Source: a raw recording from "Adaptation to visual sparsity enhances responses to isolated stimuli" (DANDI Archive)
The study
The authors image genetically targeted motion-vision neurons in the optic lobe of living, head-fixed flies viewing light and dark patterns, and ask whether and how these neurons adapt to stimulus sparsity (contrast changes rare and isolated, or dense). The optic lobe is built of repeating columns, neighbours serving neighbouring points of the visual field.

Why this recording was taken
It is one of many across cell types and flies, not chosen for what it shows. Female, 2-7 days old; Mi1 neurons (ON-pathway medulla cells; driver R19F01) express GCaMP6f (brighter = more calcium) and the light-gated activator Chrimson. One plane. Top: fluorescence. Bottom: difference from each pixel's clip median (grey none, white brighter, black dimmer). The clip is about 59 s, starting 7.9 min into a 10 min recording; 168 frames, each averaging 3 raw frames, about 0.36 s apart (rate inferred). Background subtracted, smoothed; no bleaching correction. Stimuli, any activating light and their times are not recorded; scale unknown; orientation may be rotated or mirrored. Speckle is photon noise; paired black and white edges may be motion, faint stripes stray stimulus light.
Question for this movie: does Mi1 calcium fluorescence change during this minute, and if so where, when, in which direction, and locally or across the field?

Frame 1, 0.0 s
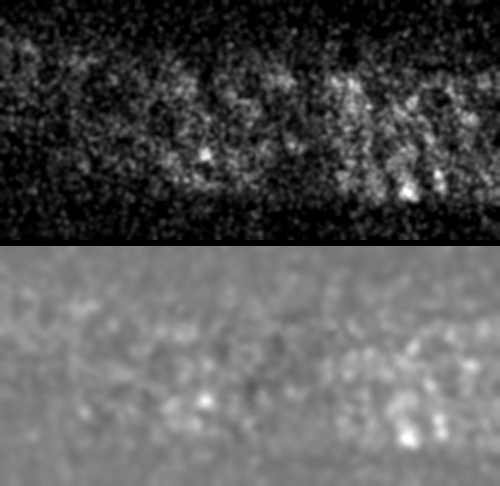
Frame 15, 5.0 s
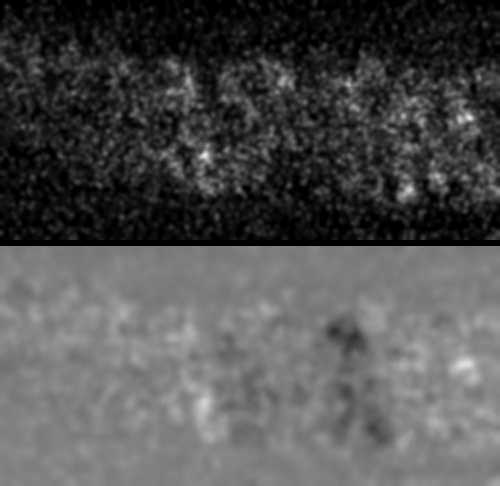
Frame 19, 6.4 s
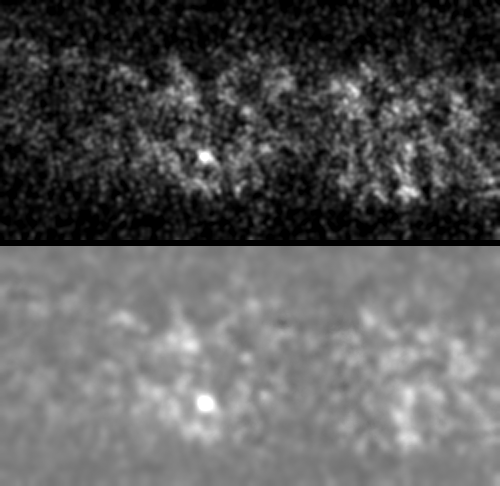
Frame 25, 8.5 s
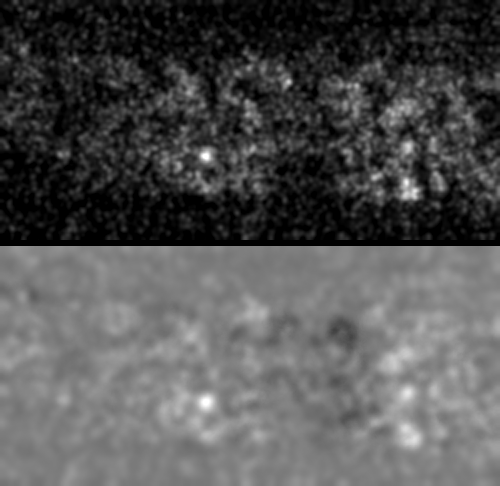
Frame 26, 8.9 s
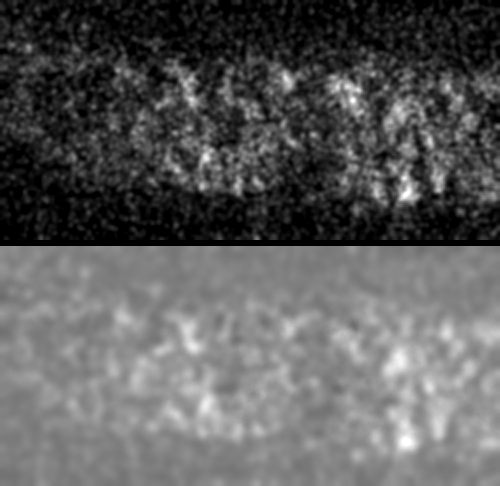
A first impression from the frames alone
Two spatial groups of Mi1 columns take turns: a central pair against columns on both of its sides. Seen: until about 12 s the far flank and mid-band site are raised while the arched strip dips repeatedly. From 13.5 to 22 s the central group is raised and the flank falls. At 35.5-42.2 s the flank and mid-band are at or above median while the arch is low. At 45-51 s the central pair is raised and both sides fade or fall below median. At 58.6 s the flank rises while the arch is low. The opposition appears several times with the same membership, and distant columns on opposite sides share a sign. Exceptions exist: all columns are low near 27 s and all are high at 43.3 s. Inference: a stimulus edge or spot, a centre-surround circuit or a slow network state could produce this. Sideways motion would not give the two outer groups the same sign.

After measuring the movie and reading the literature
Fly visual columns regroup in 15-second blocks
Two groups of columns in one fly's visual system change their relative brightness in three abrupt steps 15 seconds apart, at moments that mostly match a clock shared with other flies, so the apparent turn-taking is probably a response to the experimenters' unrecorded stimulus blocks and not two groups suppressing each other.

Mi1 neurons carry brightening signals to motion-detecting cells, one per column, so a row of Mi1 columns samples a strip of the visual field. The first reader saw a central pair of columns taking turns with columns on both sides. The test that would settle the cause, alignment to the stimulus file, cannot be run: neither stimulus nor activating light is recorded.

The grouping is real in this one fly. Most variance (71%) is shared by all 25 strips, and a second component (15%) separates central strips from both sides. The outer groups correlate at 0.91 across the centre. Centre relative to outer steps up at 13 s, down at 28 s and up at 43 s, by log steps of 0.78, -0.60 and 0.80, beyond all 57 within-block comparisons. The 13 and 43 s steps share a spatial profile (r = 0.89). Motion of about a pixel and small background variation do not explain two-fold steps.

Reciprocal exchange is not supported. At 13 s outer columns halve while the centre holds; at 28 s all rise; at 43 s the centre doubles and outer columns barely change. Raw traces are positively related in 60 of 60 centre-outer strip pairs in each of four blocks. In the quiet blocks, however, that is mainly a shared decay: once it is removed, 27 of 60 pairs at 13-28 s are no longer positive, the lowest at -0.64, so limited relative opposition in that block remains possible.

Timing points to the experiment. The steps are 15 s apart. In three other flies, recorded in later parts of their sessions, 7 of 10 boundaries on the same grid show a change of state, each clip above its own time shifts (p 0.014 to 0.021), and of 12 periods tried 15 s fits best. Against this, 3 boundaries were missed and many changes lie off the grid, and I had seen the traces before choosing the period. An early clip fits weakly (2 of 3, p 0.041) and another not at all (0 of 4). A circuit has no reason to share a clock phase between flies; a stimulus protocol does. Two of three later clips seem to regroup columns by block in other layouts (by eye).

Seen: the grouping, the steps and the shared timing. Inferred: that these are visual stimulus blocks, and that central columns view a different part of the pattern. Surround normalization known for Mi1 (PMC10256145) and transient-plus-plateau responses (PMC13211874) may contribute. The source paper was not openable; its abstract in the record mentions neither groups nor blocks. The likeliest result is ordinary: stimulus-driven responses that differ with position in the visual field.

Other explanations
1. Centre-surround or lateral suppression between Mi1 groups on top of the stimulus (about 15% as main cause of the grouping). For: normalizing surrounds known for Mi1; outer columns fall while the centre persists; 27 of 60 detrended pairs not positive at 13-28 s, minimum -0.64. Against: 58-60 of 60 positive in the other three blocks; centre doubles at 43 s with outer columns nearly unchanged. 
2. Chrimson activating light in some blocks (about 10%). For: genotype; light can come in blocks. Against: field-wide light would not by itself give column-specific change. Untestable here. 
3. Spontaneous network state (about 3%). Against: a phase shared across flies in 7 of 10 held-out late boundaries. 
4. Motion, focus, stray light, or image processing (about 2%). The clip is one minute, averaged 3 frames, background-subtracted and median-differenced. Against: about 1 px shifts, two-fold steps in raw fluorescence, small background variation, same profile at 13 and 43 s. A slow focus change cannot be measured in one plane. 
5. Mean or median subtraction: creates part of the apparent opposition (about -0.4 from shifts alone), not the grouping, which is in raw ratios.

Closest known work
Nearest opened: PMC10256145 (passages). Mi1 GCaMP6f responses to a local luminance step, amplitude suppressed and dynamics altered by surround contrast. Same: cell type, indicator, dependence on what surrounds a column. Different: controlled stimuli, single cells, no map of column groups. 
PMC13211874 (opened, passages): Mi1 gives a transient then a sustained plateau at full-field light onset; feedback neuron C2 shapes Mi1. Different: full-field flashes, no column groups. 
PMC6823504 (opened, passages): Mi1 under full-field stochastic stimuli; a method paper. 
PMC8371135 (not opened; abstract): contrast-opponent inputs in the OFF pathway; different cells. 
Left as new: only this clip's particular layout of a central group against both sides, and its slower central decay, both of unknown cause. No paper on Mi1 groups taking turns was found.

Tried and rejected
Mean-removed correlation as evidence of opposition: subtraction builds in negativity, and independent shifts break the left-right locking. Correlations of clip-normalised block patterns (-0.92 to 0.88): partly forced; replaced by steps from disjoint frames. Circular shifts of the block label in the main clip (r 0.87, 95th percentile 0.85, maximum 0.89): weak alone, as only two cycles fit. My earlier statements that the grid is absent from both early clips, and that detrended centre-outer relations are never negative, were too wide and were withdrawn after a check. A flicker period was not established. First motion script failed, rewritten with a positive control.

